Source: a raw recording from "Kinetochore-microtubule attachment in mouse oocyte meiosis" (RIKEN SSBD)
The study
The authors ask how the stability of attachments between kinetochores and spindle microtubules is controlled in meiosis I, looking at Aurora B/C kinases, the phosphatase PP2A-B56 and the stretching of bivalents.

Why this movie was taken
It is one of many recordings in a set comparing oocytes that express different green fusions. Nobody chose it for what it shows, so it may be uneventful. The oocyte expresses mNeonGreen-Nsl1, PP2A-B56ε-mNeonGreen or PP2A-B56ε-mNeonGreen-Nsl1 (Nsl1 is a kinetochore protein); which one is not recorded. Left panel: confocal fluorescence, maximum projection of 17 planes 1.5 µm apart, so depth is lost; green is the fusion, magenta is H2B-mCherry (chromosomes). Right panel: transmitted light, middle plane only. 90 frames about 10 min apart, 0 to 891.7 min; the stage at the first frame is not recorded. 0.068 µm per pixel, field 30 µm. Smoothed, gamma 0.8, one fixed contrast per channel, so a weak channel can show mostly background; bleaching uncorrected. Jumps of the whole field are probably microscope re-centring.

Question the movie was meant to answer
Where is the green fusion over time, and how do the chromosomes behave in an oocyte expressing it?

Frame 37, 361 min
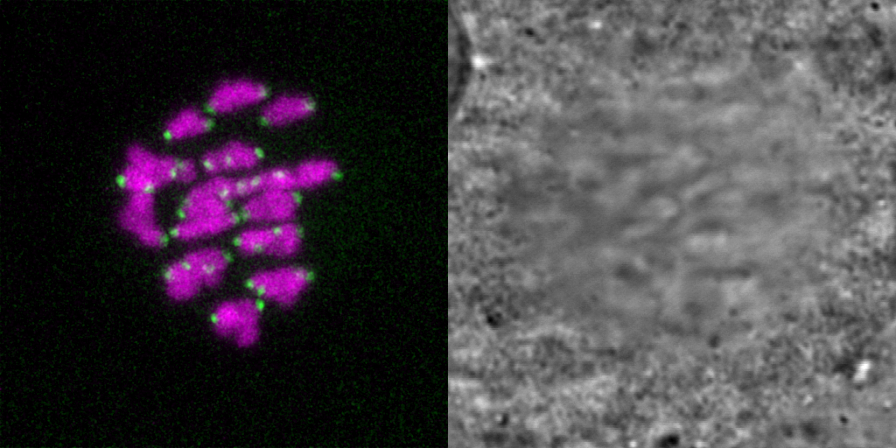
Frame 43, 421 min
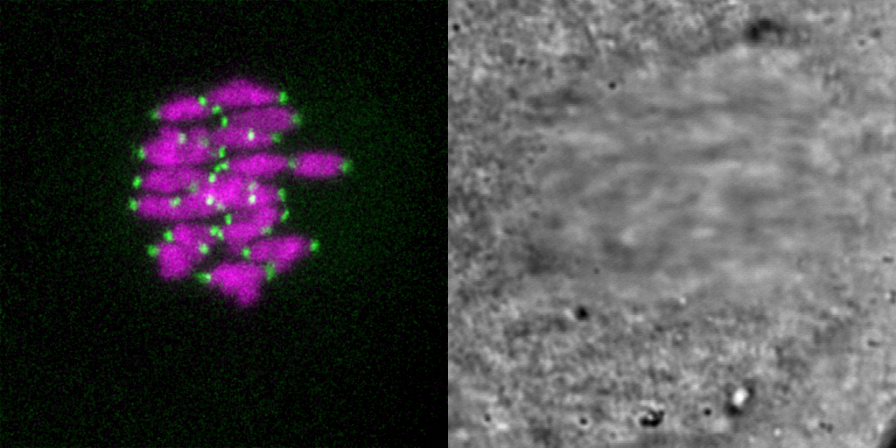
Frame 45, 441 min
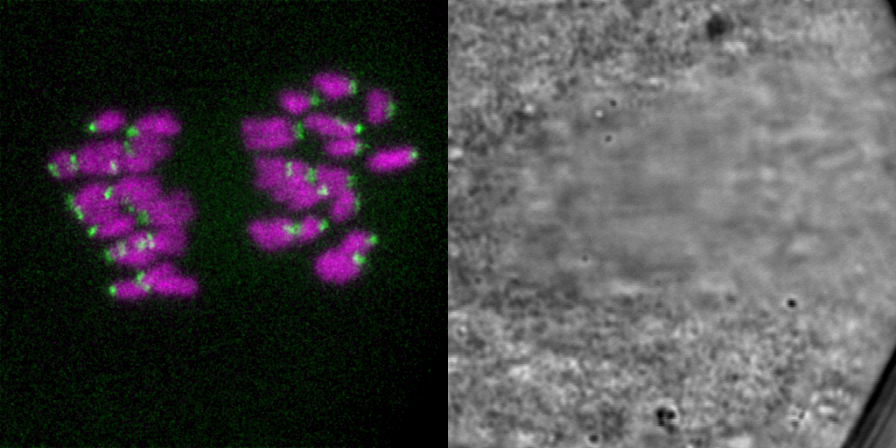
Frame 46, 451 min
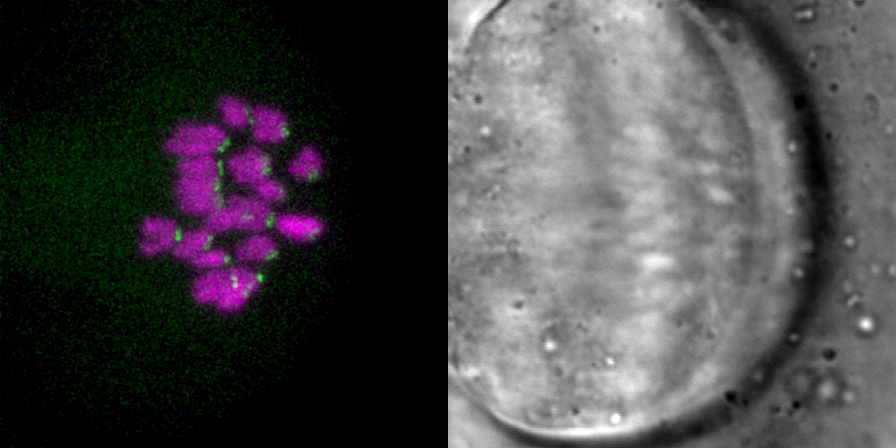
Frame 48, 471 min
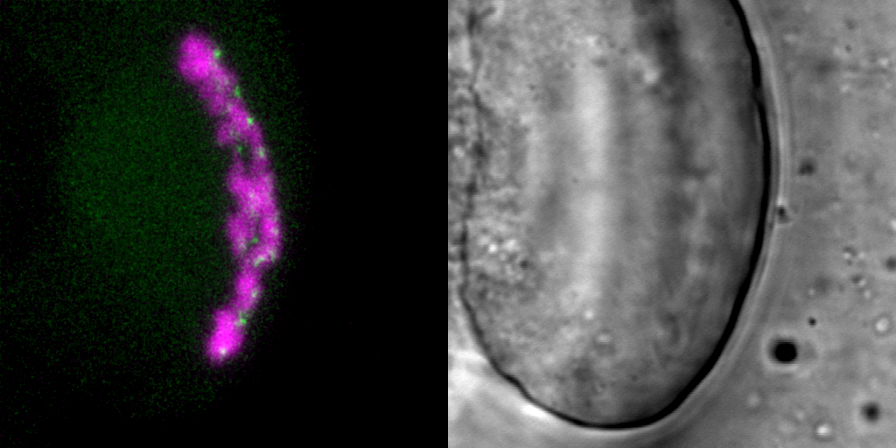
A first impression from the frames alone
Anaphase starts with a projecting chromosome that may be half of a stretched bivalent or a whole bivalent going to one pole. A body lies about 3 µm beyond the plate from about 371 to 431 min and anaphase proceeds anyway. Its low H2B content suggests one homologue stretched away from a hidden partner. In the 421 min close-up, however, a kinetochore spot is visible at each end, which would also suit a small complete bivalent. A rod at the same place leads at 441 min, and at 451 min a leading rod is brighter in H2B than its neighbours and lacks a clear outer kinetochore. If it is an unseparated bivalent, this would be nondisjunction caught live. If it is a homologue, it shows that the checkpoint tolerates strong mispositioning of an attached bivalent.

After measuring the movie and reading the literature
Chromosome sticking out before division, probably half a pair
In one mouse egg cell, a piece of chromosome stuck out from the lined-up chromosomes for about an hour before division; it was probably one partner of a large pair, but where its other partner went, and whether division was even, could not be shown.

What cannot be tested comes first. These are maximum projections, so the partner of the projecting body, any link between them, and the final chromosome numbers are not settled. Tests run on the second pass removed two of my earlier arguments.

The observation holds. In this 1 oocyte a body projects from the metaphase I plate in 7 of 7 frames from 371 to 431 min, and a rod leads the right-hand set at 441 and 451 min. From 391 to 431 min its outer kinetochore is 2.1-2.9 µm beyond the next one.

It is probably one homologue of a large bivalent. That bivalent lay alone until about 341 min with a kinetochore at each end, holding 250-270 k of H2B. It lay end-on to the plate at 351-361 min, and the body then occupies its place with 129-143 k, about half. However, the smallest whole bivalents hold 116-134 k, so mass does not decide.

The better evidence is a single kinetochore. In frame 40, the one frame where the body is isolated, it has a spot only at its outer end, and the inner end gives at most 7.5 units against roughly 50-160 for detected spots. A second projecting body has spots at both ends. Frames 38, 41 and 42 also lack an inner spot, but frames 39, 43 and 44 have one close enough to be an inner kinetochore. The count is thus 4 of 7 for and 3 of 7 ambiguous.

I first paired the body with a kinetochore near the equator, which gives 7.4-8.4 µm against 4.1 µm on average in hand-picked controls. The argument that the gap sits at the midpoint fails: in this crowded lane some spot would fit at a random position with chance 0.78-0.93 per frame. A bridge is not shown either: the gap is brighter than blur predicts in 3 of 7 frames and dimmer in 4 of 7. Hyperextension is therefore inferred only.

At 441 min the rod has one outer kinetochore and 119-120 k of H2B, as one homologue should, though a small bivalent would weigh the same. Anaphase spots are balanced, from 21/21 to 23/23 at most thresholds, but not 20/20. I count about 20 bodies in the egg by eye, while automatic counts range from 18 to 25. Nondisjunction is not supported and not excluded.

Of 3 other movies, 0 show the two-piece form and 2 show an off-plate bivalent near anaphase. Anaphase with rare misaligned bivalents is known (PMC3898714). What remains is one followed example; cause, attachment and checkpoint state are untested. The source paper's text was not available.

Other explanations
1. Whole small bivalent beside the plate (about 22%), going undivided to the polar body or separating normally. For: H2B of 129-143 k overlaps the smallest bivalents (116-134 k); a possible inner spot in frames 39, 43, 44, giving 3.7-3.9 µm, a normal length. Against: no inner spot in frames 38, 40, 41, 42, and clearly none in frame 40; the large bivalent would have to merge into the plate as a small one emerged in its place; only one clear kinetochore on the anaphase rod. If undivided this would be nondisjunction (about 7%); the counts cannot exclude it.
2. Two univalents already separated (about 10%, included in the 70% above). For: deep gap in frame 40 (21.9, below the 38.5 predicted without any bridge). Against: the body holds its position for an hour; its partner is not identified, so constant spacing cannot be claimed.
3. Chance overlap of neighbours in projection: can create the apparent partner; not excluded.
4. Drift, focus loss, saturation or repeated frames making the body: not supported (H2B total steady at 3.0-3.3 million in frames 26-45; few saturated pixels).

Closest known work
PMC3898714 (passages opened), the nearest: states that the first meiotic division is unaffected by rare achiasmatic chromosomes or misaligned bivalents. Same: anaphase with something off the plate. Left as new: only one followed example with kinetochore and H2B measurements.
PMC3816256 (passages opened): bi-oriented bivalents overstretch in Sgol2 mutants. Differs: mutant; my stretch value is inferred.
PMC4755749 (passages opened): human oocytes have weakly associated bivalents with gaps, and univalents. Differs: species, age, and mostly fixed material.
PMC3220673 (passages opened): robust SAC in mouse oocyte halves. Differs: assay.
PMC12457643 (passages opened): bivalent stretching differs across the equator. Differs: Kif11 dosage.

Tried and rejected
Results against my first reading, a check: (a) gap-midpoint test: matches within 0.45 µm in 7 of 7 frames, but null chance is 0.78-0.93 per frame, so it is withdrawn; (b) bridge test: the gap minimum exceeds the no-bridge blur prediction in 3 of 7 frames (39, 41, 44) and is below it in 4 of 7 (38, 40, 42, 43), so there is no evidence of a link, and the gap ridge of a check is withdrawn; (c) automatic egg counts: 18-25 bodies in frames 84-90 depending on settings, and the same settings give 17-24 on dispersed frames 18, 20, 21 where 20 is expected, so they cannot tell 19, 20 or 21; the by-eye 20 is not proof; (d) anaphase spots: 23/23, 22/23, 22/22, 21/21, 15/15 left/right by threshold: balanced, but not 20/20, so it neither confirms nor excludes a 1-chromosome error; (e) MII kinetochore spots: 296 or more at the thresholds used, all noise, unusable.
Also rejected: body segmentation of the anaphase sets; partner-band H2B, 189-229 k, contaminated by neighbours. H2B alone does not separate the two readings. The plate offset of the pair (3.6-4.5 µm) depends on the partner chosen. Control lengths were hand-picked.

